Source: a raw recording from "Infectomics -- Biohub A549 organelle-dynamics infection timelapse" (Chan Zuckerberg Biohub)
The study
Live A549 human lung adenocarcinoma cells carrying fluorescent reporters are imaged in 3D over time on Mantis, a combined label-free and light-sheet microscope. Three conditions were filmed with this marker, 81 fields each: uninfected (no virus or vehicle), dengue virus and Zika virus, both viruses at MOI 5.

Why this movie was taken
It is one of many fields from the dengue well (B3), collected to follow cells during infection beside uninfected and Zika wells. It was not chosen for what it shows and may be uneventful. Left: fluorescence, green = CAAX-mScarlet (plasma membrane), magenta = H2B-IFP (nucleus). Right: label-free phase of the same field, one plane. 11 frames, 120 min apart, 5 to 25 h after infection (taking the archive's 'hours post perturbation' as the first frame); 0.260 µm per pixel. No channel reports which cells are infected. Fluorescence is a projection that may miss part of the cells' depth, shown with gamma 0.7 and fixed contrast; the brightest parts can saturate. Bleaching, drift and focus are uncorrected. Fields of one well can overlap, so they are not independent replicates.

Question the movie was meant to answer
What, if anything, changes in the shape, membrane, nuclei, label-free appearance and number of cells over this period in the dengue well?

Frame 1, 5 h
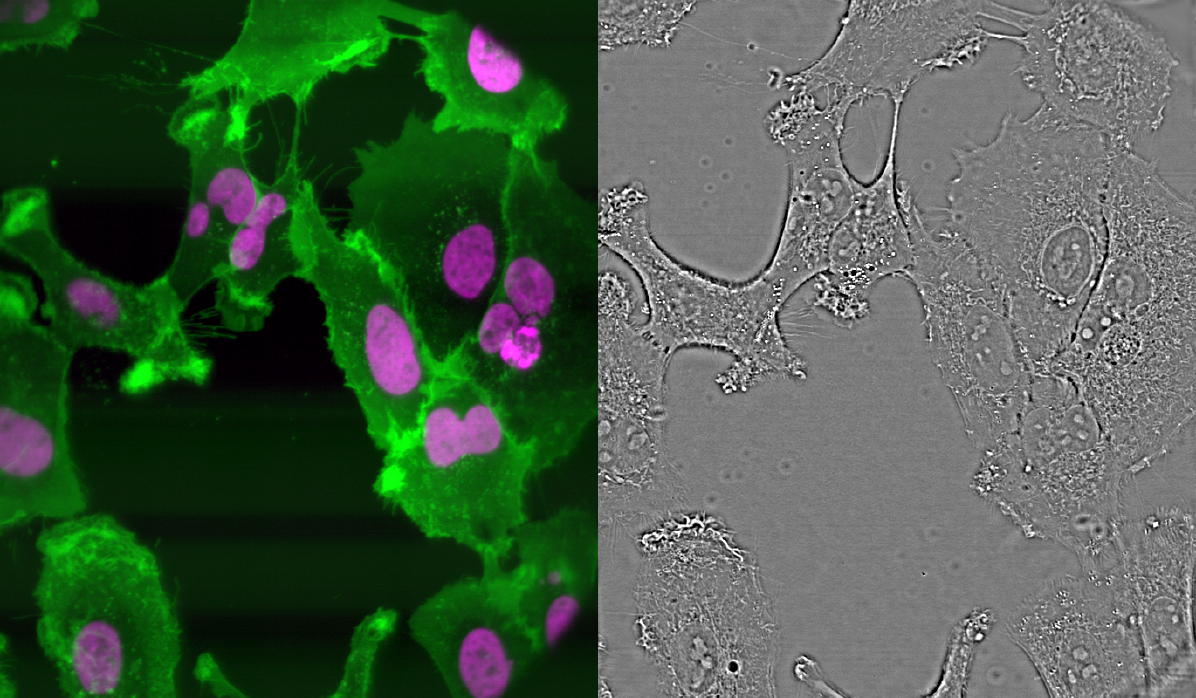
These are A549 lung carcinoma cells, an epithelial line that crawls, spreads and divides on the substrate. CAAX-mScarlet is anchored in the inner leaflet of the plasma membrane by its lipid tail, so it brightens where membrane folds or stacks; H2B-IFP marks chromatin. In other work, dengue virus enters by endocytosis, translates its RNA at the ER and replicates in ER-derived vesicles, with new virus typically appearing from roughly half a day onward. The experiment asks whether that largely cytoplasmic programme alters cell shape, membrane, nuclei or survival. No marker identifies infected cells.

At 5 h the cells are subconfluent, adherent and apparently motile: they are thinly spread, with membrane-rich ruffles at their edges, fine filopodia or retraction fibres, and thin strands bridging neighbours. Nucleoli and cytoplasmic granules are clear in phase, and no cell is evidently rounded in mitosis.

Nuclei are already irregular. One is bilobed, and the upper-central cluster holds lobed and small separate nuclei. A cell in the right-hand group carries two oval nuclei, the smaller with two bright nucleoli in phase, and against them a lumpy, brighter H2B body that looks honeycombed in phase. No CAAX border separates the three, so one cell probably holds all of them, and the lumpy body could be an abnormal extra nucleus or engulfed chromatin. Uninfected cells filmed at the same hour also include multilobed and multinucleated ones, so these defects are a baseline and cannot be credited to dengue.

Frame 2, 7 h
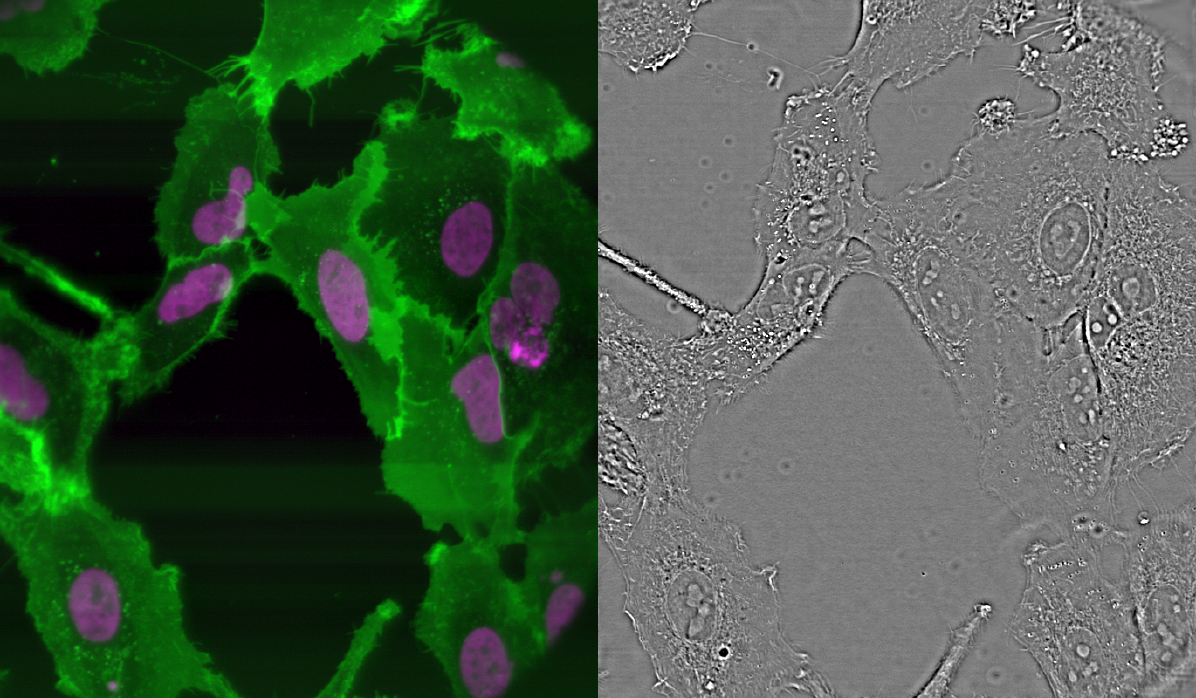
The cells are crawling and remodelling their contacts, driven probably by actin protrusion at the front and actomyosin contraction behind. The elongated central cell has moved toward the upper cluster, and its new CAAX-rich lamella overlaps the large flat cell beside it. The clustered cells have spread and closed much of the gap between them, while a long, thin process on the left is probably a retracting tail.

Some nuclei have changed shape without visible division: the bilobed nucleus in the lower central cell is now a wedge against a neighbour's border. Its earlier shape may therefore reflect mechanical deformation rather than chromosome missegregation. In the cluster, the small H2B body no longer stands apart, and the upper nucleus carries a bud with its own nucleolus; the cells moved too far to say whether these are the same chromatin. The lumpy H2B body in the right-hand cell is about twice as bright as the two nuclei beside it, so its chromatin is more compact or more heavily stacked.

The upper-right cell shows little H2B because its nucleus has slipped to the cut-off corner of the imaged fluorescence; nothing here establishes death. Motility in the group looks intact, with no evident virus-specific injury.

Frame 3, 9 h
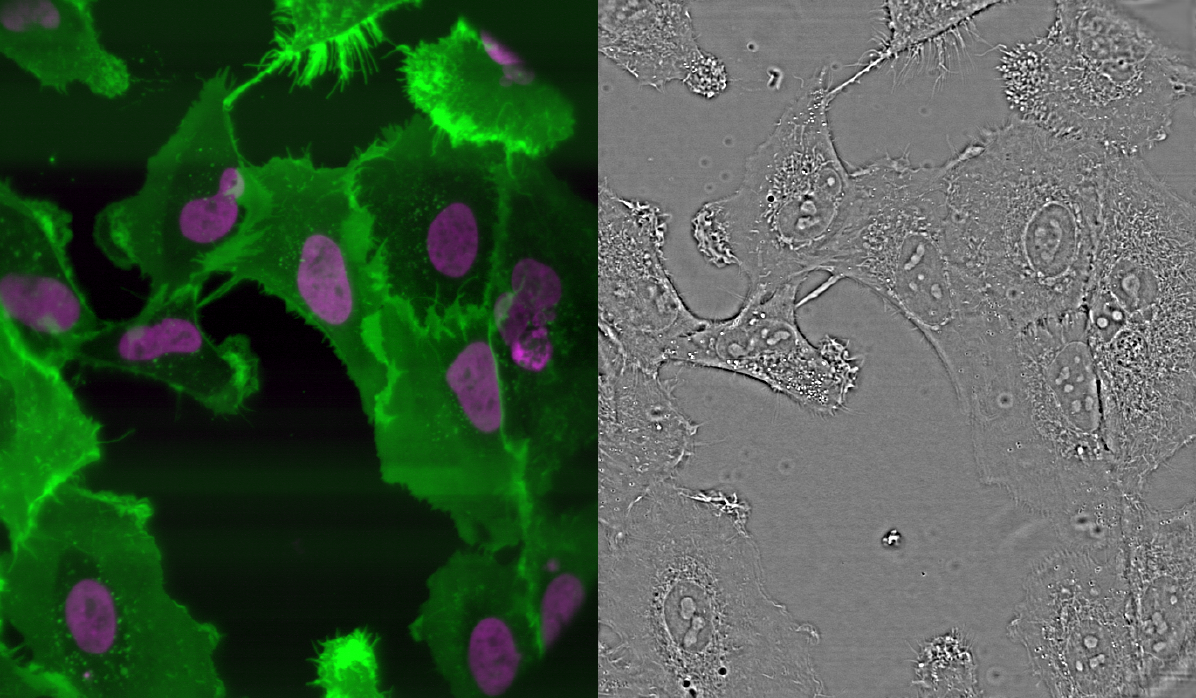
The cells are repolarising and pulling apart their contacts, which suggests that protrusion, adhesion turnover and contraction all still work. In the central cluster, the small lower cell has swung away from its upper neighbour and pushed out a CAAX-rich, ruffled lamella into open space, while thin strands still tether it to the group. The upper cell has made a similar ruffle on its free side. The cell above the cluster has withdrawn, leaving a fringe of retraction fibres and one taut strand, and the process at the bottom has shortened into a compact, ruffled tip.

The upper cell's nucleus keeps its bud on a narrow neck, so this lobulation is stable over hours. The lumpy H2B body in the right-hand cell looks dimmer, but the two nuclei beside it have dimmed equally and it is still about twice as bright as they are. That points to fading of the reporter rather than breakdown of the chromatin.

Phase shows an intact nucleus in the upper-right cell, whose H2B is cut off along the diagonal corner of the fluorescence field. No cell is visibly dividing or dying, and nothing points specifically to dengue.

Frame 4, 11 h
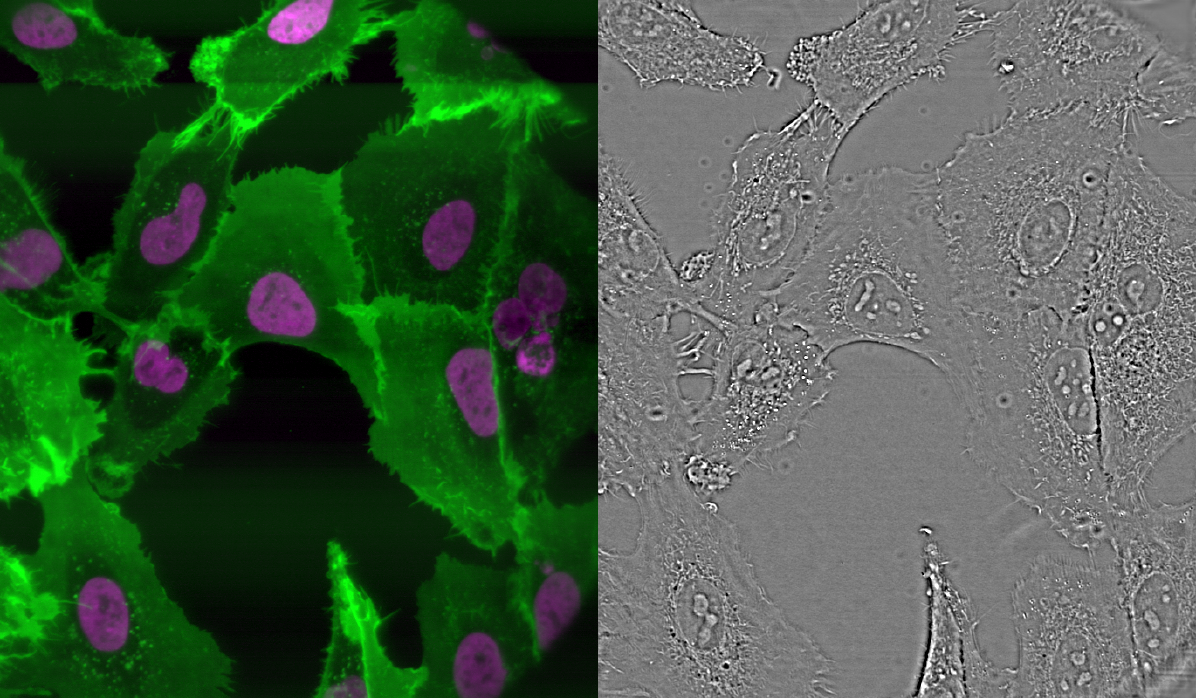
The cells are still repolarising. The small cell of the central cluster has abandoned its earlier front: the ruffled lamella that faced open space is gone, and a ruffle now meets the lower-left neighbour. Its body has broadened, with short membrane bridges to the cell on its left. The adjoining central cell has spread a broad lamella and its nucleus has rounded up, while its smooth concave free edge suggests contractile tension between adhesions. A cell has advanced from above and joined the cluster through several strands.

The small cell's nucleus has folded into a compact, notched shape and the upper cell's bud now has a broader neck, supporting deformable lobulation. In the right-hand cell, tiny round H2B bodies now resolve between the two nuclei and the lumpy one. The bright spots in phase lie inside the smaller nucleus and are its nucleoli, so this is a living, binucleated cell with a third abnormal body and probable micronuclei. The lumpy body has kept its size and relative brightness, which gives no sign of digestion.

The bottom tip now looks like part of an entering cell rather than just a shortening process. No division or death is visible, and nothing is specific to dengue.

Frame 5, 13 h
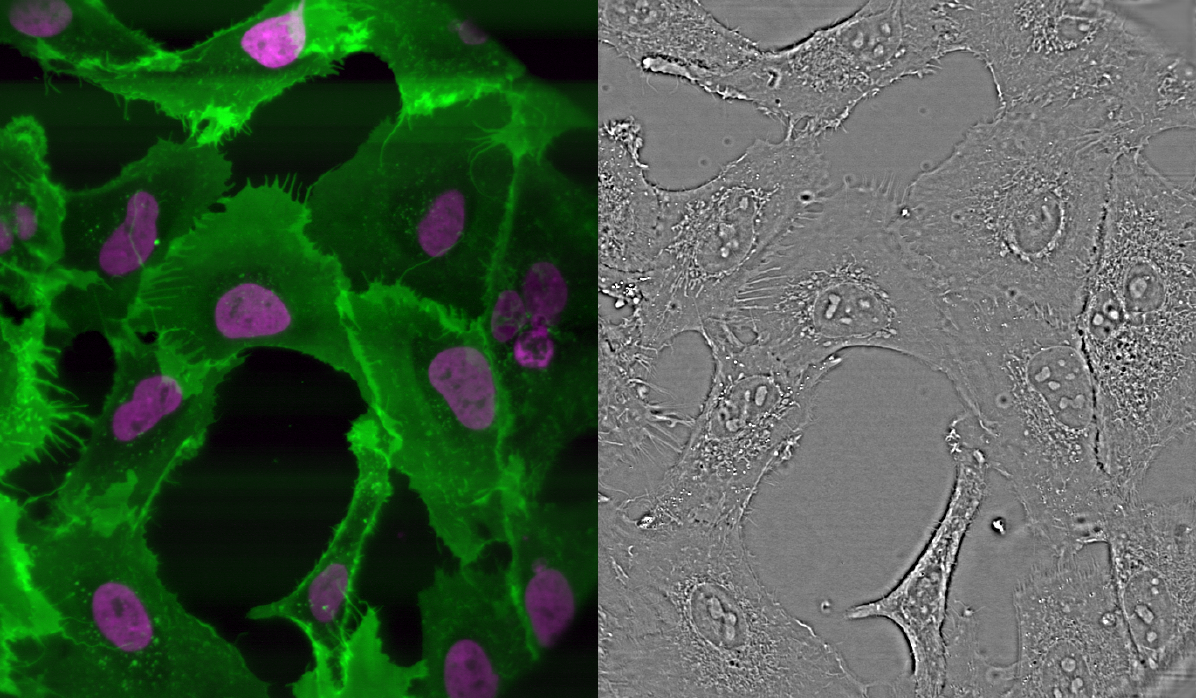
The cells are still migrating and exchanging neighbours, so their adhesion and contractile machinery appears to remain functional at 13 h. The cell entering from below has crawled well into the gap as a thick spindle with its nucleus in view; its ruffled leading tip meets the flat cell on the right, while a forked rear probably remains anchored at two points. The cell that had joined the cluster from above has withdrawn and elongated sideways toward its neighbours. The large left cell has also pulled back, leaving many retraction fibres.

The small central cell has spread downward and its compact, notched nucleus has opened into an elongated bilobed one, further support for reversible deformation. A thin CAAX line crossing the upper cell's nucleus is probably a membrane fold or overlapping cell edge. At the left edge, two faint H2B bodies replace one large nucleus; lobulation, a different cell or an unseen division are all possible.

The right-hand cell's H2B ring and rounded bodies persist. No death is visible, and nothing identifies a dengue effect.

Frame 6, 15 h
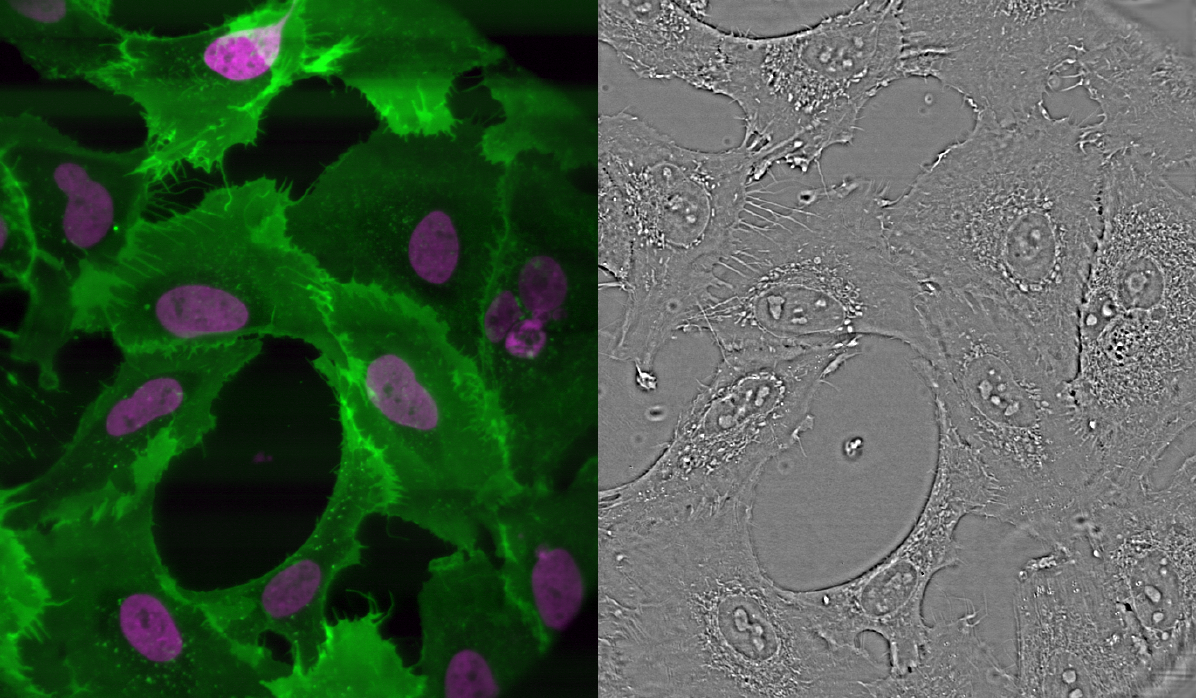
The cells are tightening into a ring around the central gap, still migrating and holding tension at 15 h. The spindle cell that entered from below has swung sideways, shortened its forked rear and spread against the lower-left cell. It now curves along the gap's lower and right sides, and its smooth concave border probably reflects contraction between adhesions. The right-hand neighbour's nucleus has shifted toward the gap, while the upper central cell's nucleus has stretched along its free edge.

The cell at the top has crawled down to meet the central cluster, where long strands now bridge the gap. The large left cell has almost withdrawn, leaving streaks of CAAX membrane on the substrate.

The line across the upper cell's nucleus is gone, favouring a transient fold or overlapping edge, and its bud is distinct again. The right-hand H2B ring persists. A small body with faint H2B lies in the gap; it may be drifting debris, and no cell is seen dying or dividing. Nothing identifies a dengue effect.

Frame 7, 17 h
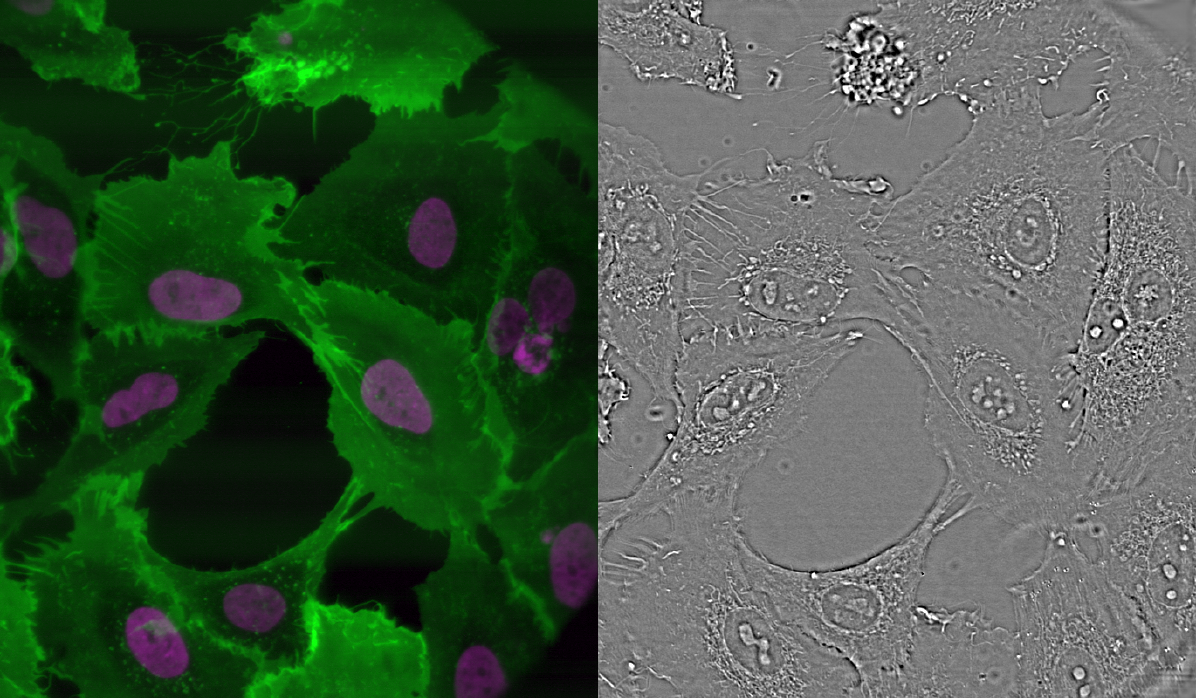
The cell at the top of the field appears to be dying, the first likely death in this movie. At 15 h it was spread, with visible nucleoli; by 17 h phase shows a compact, highly refractile cluster of blebs, with bubble-like CAAX membrane. Long, branched retraction fibres mark where it pulled away from its neighbours. Its large H2B nucleus is gone, leaving only a small, faint body. Apoptosis is the likeliest cause: caspase-driven contractility would collapse and bleb the cell as chromatin breaks down. Mitotic rounding fits poorly because no bright condensed chromosomes are visible, although some chromatin may lie outside the captured depth.

The other cells stay spread and mobile. The central upper cell extends a lamella into the vacated space, and the curved cell below the gap has shifted left with a rounder nucleus. The right-hand H2B ring persists. The small body in the gap has gone, supporting drifting debris.

Dengue could have caused this death, but one unmarked cell cannot show that; uninfected A549 cells also die occasionally.

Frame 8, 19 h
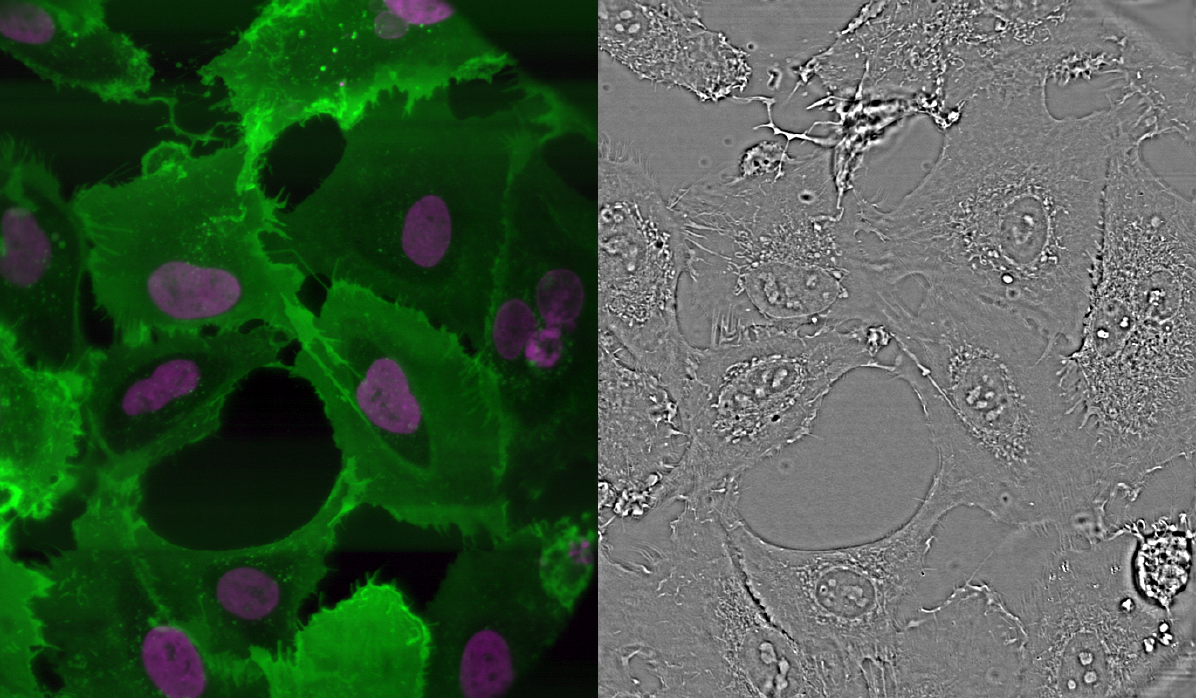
A cell at the lower right edge is probably dying by apoptosis. At 17 h it was spread around a large oval nucleus; now phase shows a small, refractile, rounded body with blebs scattered beside it, and H2B is reduced to small fragments inside bubbled CAAX membrane. Mitosis is less likely because no chromosome plate is visible.

At the top, the blebs have collapsed into a taut, spiky, branched structure, partly out of focus, that ties the upper cell to the central cluster. It is probably the shrinking corpse of the cell that blebbed at 17 h, still held by its retraction fibres. The large H2B nucleus now at the upper edge does not argue against that death: it lies in the flat neighbouring cell and carries faint round companion bodies, like the nucleus last seen at the upper right at 13 h. Those companions are probably micronuclei. This neighbour also shows many bright CAAX puncta, perhaps endosomes or internalised debris.

The central cells stay spread, but small gaps have opened along their contacts, probably through contraction. The upper central cell has more CAAX puncta above its nucleus, perhaps internalised membrane. The right-hand H2B ring persists. Two probable deaths in one unmarked field cannot be attributed to dengue.

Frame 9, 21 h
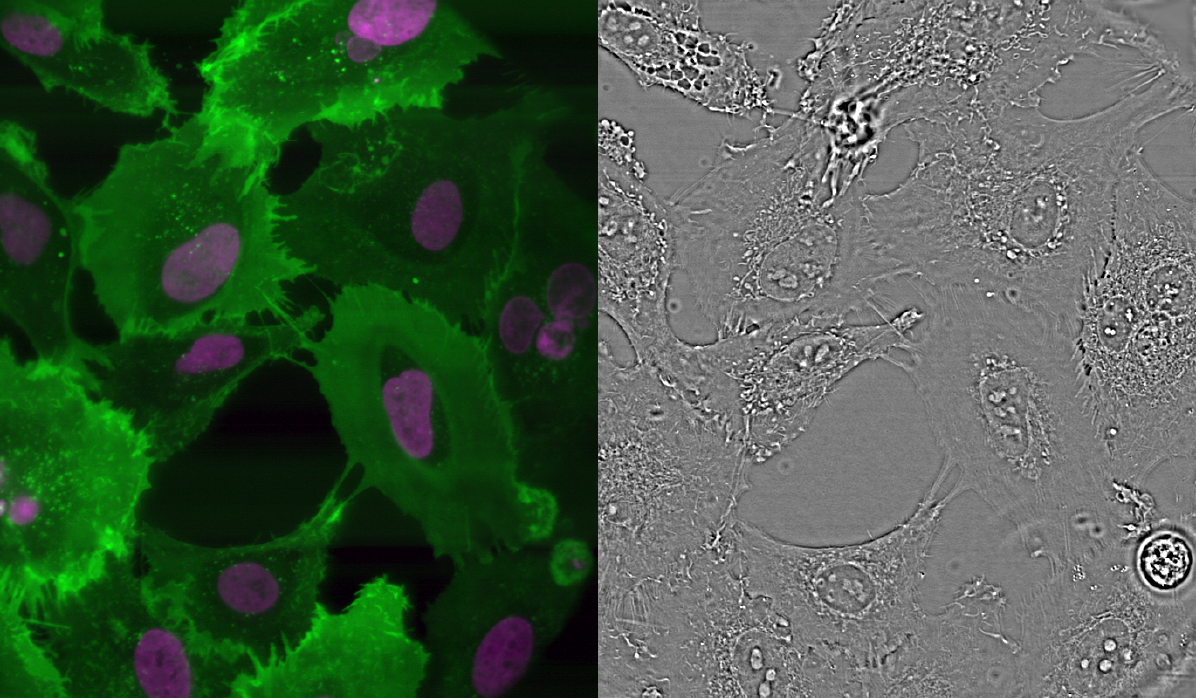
The lower-right cell has gone further through its probable apoptosis. It is now a compact, detached-looking sphere with a granular interior, and only a trace of H2B remains inside its shrunken CAAX shell. Separate CAAX-rich, bubbled material beside it, touching the neighbouring cell's tip, may be shed fragments.

The other cells stay motile. The left cell advances toward the gap behind a broad, ruffled lamella, carrying many CAAX puncta that may be endosomes or small surface folds. It brings small round H2B bodies into view, either micronuclei or chromatin fragments, while its main nucleus may lie outside the field. The right central cell has spread, keeping only thin tethers to the curved cell below. The small central cell has narrowed.

At the top, the spiky structure has contracted into a rounded knot, as a drying-up corpse would when its anchoring fibres give way. The neighbouring cell's large, intact nucleus moves further into the field with its two faint round companion bodies, and remains distinct from the knot. The upper-left cell has become foamy with phase-dark vacuoles that CAAX does not outline. Swollen ER or endosomes fit better than plasma-membrane-coated macropinosomes; the cell remains spread, and dengue involvement is unproven.

